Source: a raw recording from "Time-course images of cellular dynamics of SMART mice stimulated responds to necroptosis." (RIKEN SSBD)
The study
Primary peritoneal macrophages and embryonic fibroblasts from transgenic mice expressing SMART, an ECFP/Ypet FRET sensor built on an MLKL fragment that reports RIPK3-MLKL activation, were imaged in culture, untreated or given various cell-death stimuli, some with a RIPK3 inhibitor or on Ripk3 or Mlkl knockout backgrounds.

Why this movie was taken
It is one condition of that set: Mlkl-/- peritoneal macrophages given 1 µM BV6 (IAP inhibitor) and 20 µM zVAD (caspase inhibitor). A matching untreated Mlkl-/- recording exists. The time of drug addition relative to this clip is unknown. Single panel, widefield (DeltaVision, 60x oil), 37 °C; 25 frames, 2 min apart, from 24 to 72 min of a longer recording. Small cropped field, enlarged 2x to 0.107 µm/pixel (400 pixels, about 43 µm across). Grey is summed CFP + FRET sensor fluorescence: it shows cell shape and sensor content, not sensor activation; no ratio is shown. Background was subtracted per frame, with light smoothing, one fixed contrast and gamma 0.7. Events outside the excerpt, or out of focus, cannot be seen.

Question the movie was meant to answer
How do Mlkl-/- macrophages given BV6 + zVAD behave over this period, and do their shape, position or sensor fluorescence change?

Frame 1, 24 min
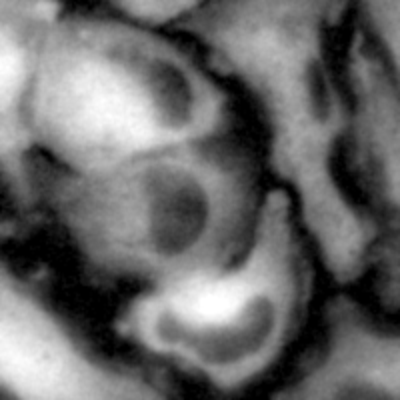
These are living peritoneal macrophages, packed together and adherent, each filled with the SMART sensor. Normally cIAP proteins hold RIPK1 in pro-survival signalling, and caspase-8 keeps RIPK1 and RIPK3 in check. BV6 removes the first brake and zVAD the second. In other macrophage work this combination, often helped by autocrine TNF, lets RIPK3 phosphorylate MLKL, which oligomerises and breaches the plasma membrane. These cells lack MLKL, so the experiment asks whether they stay intact when the upstream signal may be on but the executioner is missing. The summed fluorescence cannot show whether RIPK3 is active here.

At 24 min the visible cells look intact. The sensor is retained throughout the cytoplasm and largely excluded from smooth-edged, darker compartments that are probably nuclei: oval in two neighbouring cells, kidney-shaped in the cell below them, where brighter cytoplasm fills the indentation. That brightest cytoplasm is probably where the cell body is thickest, since widefield light sums through depth. The kidney-nucleus cell extends a blunt process up between its neighbours, and a long, flattened cell lies alongside, shapes that need a working cytoskeleton. None shows ballooning or loss of sensor, although one frame cannot tell whether they are moving or how long they have been exposed to the drugs.

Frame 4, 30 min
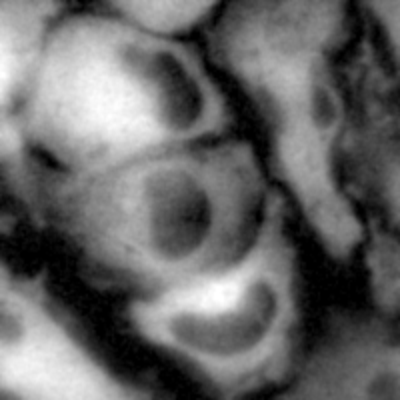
The macrophages are actively remodelling their edges, so the drugs have not stopped their cytoskeleton. The middle cell spreads a thin sheet of cytoplasm into the gap beside the elongated cell, mostly within the first two minutes, and by 30 min a fainter sheet also lies along its opposite margin. The kidney-nucleus cell pushes out a rounded, lobed knob by 28 min that has become a tapered point by 30 min, while its upward process narrows and dims. The elongated cell draws its tip back by nearly 2 µm between 28 and 30 min and becomes narrower there, so retraction is as much part of this activity as extension. Protrusions that turn over within minutes are probably actin-driven ruffling and lamellipodia, ordinary macrophage behaviour. The brief knob could instead be a pressure-driven bleb, but it did not grow or spread.

Every cell that can be followed keeps its sensor and its dark nuclear compartment, with no swelling or sudden dimming, so membranes appear intact. That fits protection by MLKL loss, but would look the same if RIPK3 had not yet been activated.

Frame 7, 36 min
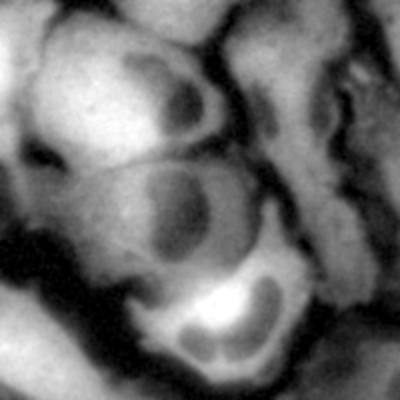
The elongated macrophage reverses its withdrawal and extends forward, pushing its broad tip past its neighbours. It advances about 3-4 µm by 32 min, roughly half of it ground it had just given up, pauses, then widens and reaches the flank of the kidney-nucleus cell by 36 min, nearly 3 µm beyond its position at 24 min. Such stepwise advance is probably actin-driven protrusion, with pauses as new adhesions form. A large neighbour behind it moves at the same time, advancing its corner about 2 µm along the upper cell's margin.

The kidney-nucleus cell bulges toward the elongated cell and keeps its upward process. At 32 min only, a bright fold lies over the middle cell where the two meet, probably a ruffle from one of them. The kidney-nucleus cell's nuclear compartment stays continuous until 34 min, then appears as two lobes with brighter cytoplasm between them at 36 min. The indentation has probably deepened as the nucleus bends or turns, with any bridge hidden by overlying cytoplasm; one frame cannot establish fragmentation. The upper cell's nuclear compartment also changes outline.

No cell balloons or abruptly loses sensor, so membranes still appear intact, whatever RIPK3 is doing upstream.

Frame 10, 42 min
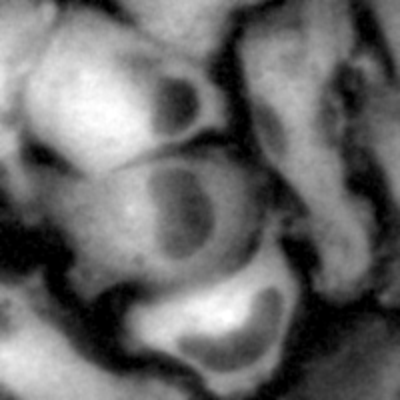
The kidney-nucleus macrophage is bending an intact, pliable nucleus as it changes shape. The two lobes seen at 36 min are already joined at 38 min, separated only by a notch, and form one smooth, curved compartment by 40-42 min. This argues against nuclear fragmentation. Cytoskeletal forces probably folded and then relaxed the nucleus, or rotated it so that the bridge came into view. The upper cell's nucleus does the opposite for now: its paler lobe fades from view and a compact, rounded compartment is left by 40-42 min, probably by tilting.

The kidney-nucleus cell is also redistributing its cytoplasm. It pushes out a ragged protrusion at its far end at 38-40 min, then draws it in to a blunt margin, while its upward process thins to a faint tip. Its flank pulls back from the elongated macrophage, so that contact was brief.

The elongated cell's tip reshapes without net advance, yet the dark compartment on its flank, probably part of its nucleus, slides about 2 µm toward the tip, so its body is catching up. The large neighbour keeps advancing along the upper cell, by another 2 µm or so. No followed cell swells or empties, so membranes still appear intact.

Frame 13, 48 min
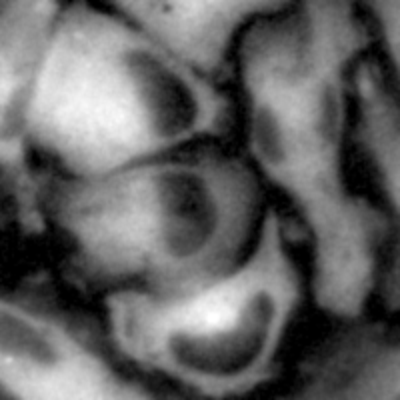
The kidney-nucleus macrophage is re-extending the end it had drawn in by 42 min, so that withdrawal was one phase of a repeating cycle. Its margin turns ragged, carries fine projections at 46 min, and becomes a broad lamella about 2 µm further out by 48 min. The brighter rim is probably a ruffle, where the sheet folds up and thickens. On its opposite flank, a ragged protrusion reaches toward the elongated cell's tip at 46 min and is gone by 48 min.

The middle macrophage meanwhile keeps its lobe in the adjoining gap until 46 min, then withdraws most of it. Contact-driven repulsion is possible, but the timing alone cannot show it.

The elongated cell now moves at both ends. Its tip gains about 2.5 µm, mostly by 44 min, while its rear margin draws forward about 1.5 µm. The large neighbour advances about 2 µm alongside. Whether it follows, pushes or fills space made free cannot be told.

The upper cell's nuclear compartment becomes one long oval by 48 min, probably by turning or unfolding. All followed cells retain sensor without ballooning, so motility and membrane integrity persist.

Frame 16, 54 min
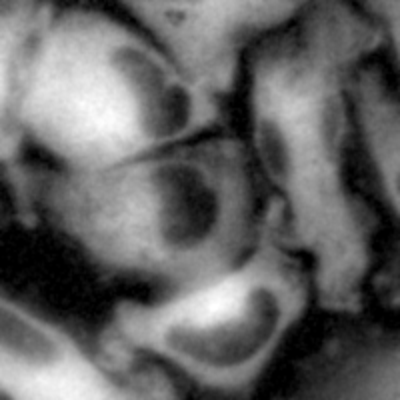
The kidney-nucleus macrophage keeps cycling its leading edge, completing a withdrawal and a new extension within about four minutes. The broad lamella is drawn in to a blunt point by 50 min, spreads again as a fan with a fingered margin at 52 min, then narrows to a neck ending in a ruffled clump. This speed suits rapid actin assembly alternating with retraction. Its upward process, a fine spike at 48 min, becomes a blunt knob beside the elongated cell.

The elongated cell makes no further net advance at its tip, but its rear margin draws forward by another 1.5 µm or so, shortening the cell. The large neighbour moves in step, filling more of the space between the upper and elongated cells. A rear that keeps coming after the front has stalled suggests contraction of the cell body, although a push from the neighbour would look similar.

The upper cell's nuclear compartment notches at 50 min and then shows a darker, rounded lobe joined to a paler one. The nucleus is probably folding or tilting; the lobes remain connected, so this is not evidence of fragmentation. By 54 min, a neighbour, probably the cell below, puts a new lobe into the gap beneath the kidney-nucleus cell.

All followed cells retain sensor without ballooning, although RIPK3 activity remains unknown.

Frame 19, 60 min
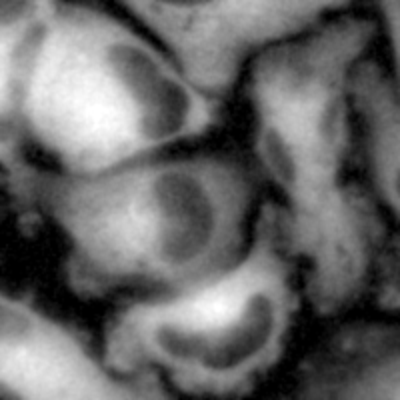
The middle macrophage is shifting its protrusive activity from one side to the other. A small lip appears on its margin facing the gap by 56 min and becomes a broad, thin lobe by 60 min, while the sheet along its border with the upper cell withdraws, mainly after 58 min, and that gap widens. Actin assembly is probably moving to the free edge.

The kidney-nucleus cell loses its ruffled clump by 56 min, spreads a ragged lamella by 58 min, and has a scalloped margin around much of its body by 60 min, so ruffling is no longer confined to one end. The neighbour's lobe beneath it vanishes by 56 min and is back by 60 min, so this edge cycles within minutes too.

The elongated cell's rear margin keeps drawing forward, by a little over 1 µm, without steady advance at its tip. The large neighbour's corner almost stops, while its side keeps pace with the withdrawing rear.

The upper cell's nuclear lobes merge into one more even compartment by 60 min, supporting folding or tilting. The middle cell's compartment looks paler, perhaps through overlying cytoplasm or focus. No followed cell balloons or empties, so membranes still appear intact.

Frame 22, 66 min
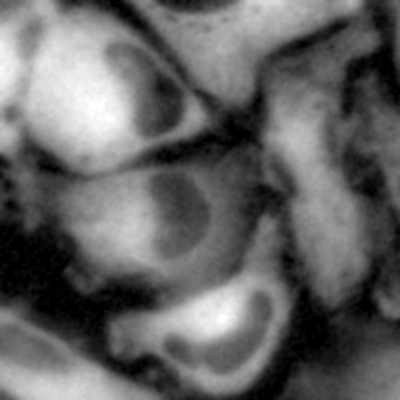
The kidney-nucleus macrophage keeps assembling and withdrawing its edges, now around most of its body. Its scalloped margin is smooth by 62 min, ragged again by 64 min and smooth by 66 min, when its far end has narrowed to a blunt knob. Its upward process thickens, stretches along the elongated cell by 64 min, then shortens to a spike. The fast reversals fit actin-driven ruffling, whereas progressive membrane failure should not repeatedly reset. Its nucleus narrows near one end but the lobes stay connected, again suggesting bending.

The middle macrophage loses its free-edge lobe by 62 min, regrowing only a small lip by 66 min, and sends a thin sheet back toward the elongated cell. The switch to the free edge proposed at 60 min was therefore temporary.

The large neighbour resumes its advance, pushing its corner about 2.5 µm into the intervening gap, fairly steadily from 60 min. The elongated cell straightens and its tip reaches forward at 64 min, then gives that ground back. Its rear margin and the dark compartment on its flank meanwhile move about 1.5-2 µm toward the tip, so the body shifts although the front does not. No followed cell balloons or loses its sensor, so membranes still appear intact.

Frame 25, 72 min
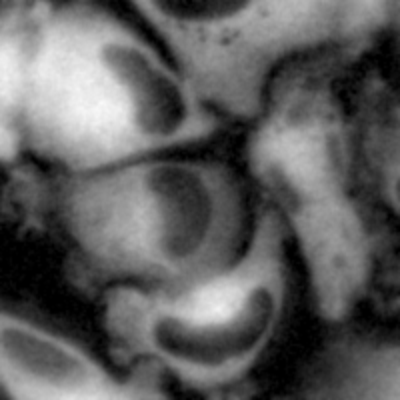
The kidney-nucleus macrophage remains fully motile as the excerpt ends. It turns its knob into a ragged fork by 68 min, draws it in by 70 min, then spreads a broad, rounded lobe by 72 min. Its upward process lengthens as a thin strand along the elongated cell, then thickens, probably as actin-driven extension followed by cytoplasmic filling. Its nucleus becomes one continuous crescent, again against fragmentation; its darker appearance could reflect less overlying cytoplasm or a focus change.

The middle cell withdraws its sheet toward the elongated cell by 72 min, leaving a smooth margin. The elongated cell's rear margin draws forward by almost 2 µm, and its sensor-rich body gathers toward the front, with only a dim, thin sheet left behind. The large cell closes part of the gap beside the upper cell from 68 min, while the lowest neighbour sends a lobe beneath the kidney-nucleus cell again.

Across these 48 minutes, followed cells retain sensor and reshape without ballooning or emptying. That fits protection by MLKL loss, but without a FRET ratio or dosing time, upstream RIPK3 activation remains unproven.

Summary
BV6 removes cIAPs and zVAD blocks caspase-8, freeing TNF-driven RIPK1-RIPK3 signalling. In other work this pair kills mouse macrophages by necroptosis (PMC5059883), for which MLKL is the executioner. These cells lack MLKL, so they should stay intact even if RIPK3 is active. From 24 to 72 min they behaved as living, motile macrophages. The kidney-nucleus cell stayed wedged against its neighbour while its edges cycled within minutes, probably by actin assembly and retraction: a lamella at 48 min, scalloping around most of the body at 60 min, a rounded lobe at 72 min. Its nucleus looked two-lobed at 36 min but was continuous again by 38 min, so it had bent or turned rather than fragmented. The middle cell kept its place while its thin sheets came and went. Two slower movements ran beneath this flicker. The elongated cell's tip drew back at 30 min, gained about 6 µm by 48 min and then stalled, while its rear margin drew forward at about 0.25 µm/min from 42 min to the end. The large cell behind it advanced about 10 µm from 30 min onward, pausing at 54-60 min. No followed cell ballooned or emptied of sensor.

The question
The macrophages change shape continually, but the kidney-nucleus, middle and upper cells barely change position, while the elongated cell and the large cell shift by several micrometres. Sensor fluorescence is redistributed within cells as they thicken, flatten or bend, with no abrupt loss. The matching untreated Mlkl-/- recording, a single small field, shows the same repertoire: ruffling edges, notched crescent nuclei and a comparable amount of change between frames. Nothing here therefore looks like a drug effect. The movie clearly answers how these few cells behave over these 48 minutes. It only partly answers whether MLKL loss protects them: there is no wild-type comparison here, dosing time is unknown and death could come later. It cannot show RIPK3 activation, because there is no FRET ratio. Even a flat ratio would be ambiguous, since knocking down Mlkl abolished the sensor's response in L929 cells (PMC6203740).

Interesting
1. The elongated cell's dark flank compartment moves about 8-9 µm toward the tip between 36 and 72 min, and the one on its opposite flank perhaps half as far. The tip gains little after 48 min, so body translocation outlasts protrusion, although the two overlap at first. The movement is fairly certain. Whether the cell contracts or is pushed by the large cell is not. Lifeact and nuclear imaging with a myosin II inhibitor would test it.

2. Nuclei keep changing outline. The upper cell's is bean-shaped at 34 min, compact and round at 40-42 min, notched at 50-56 min and a crescent at 72 min; the middle cell's goes from oval to a shallow crescent. Untreated cells also have crescents around their brightest cytoplasm, and one briefly looks divided at 50 min, so this is probably normal folding or rotation. A centrosome-Golgi region might indent the nucleus. I am moderately sure of the outlines and unsure of the cause. Confocal stacks with DNA, centrosome and Golgi labels would distinguish these.

3. Small sensor-free spots are visible in the large cell from about 48 min and now and then in the elongated cell from 38 min. They could be macropinosomes, lysosomes or lipid droplets, or may have moved into focus. Similar spots occur in the untreated cells, so they need no drug. My confidence in their identity is low. Fluid-phase dextran, LysoTracker and a lipid dye would identify them.

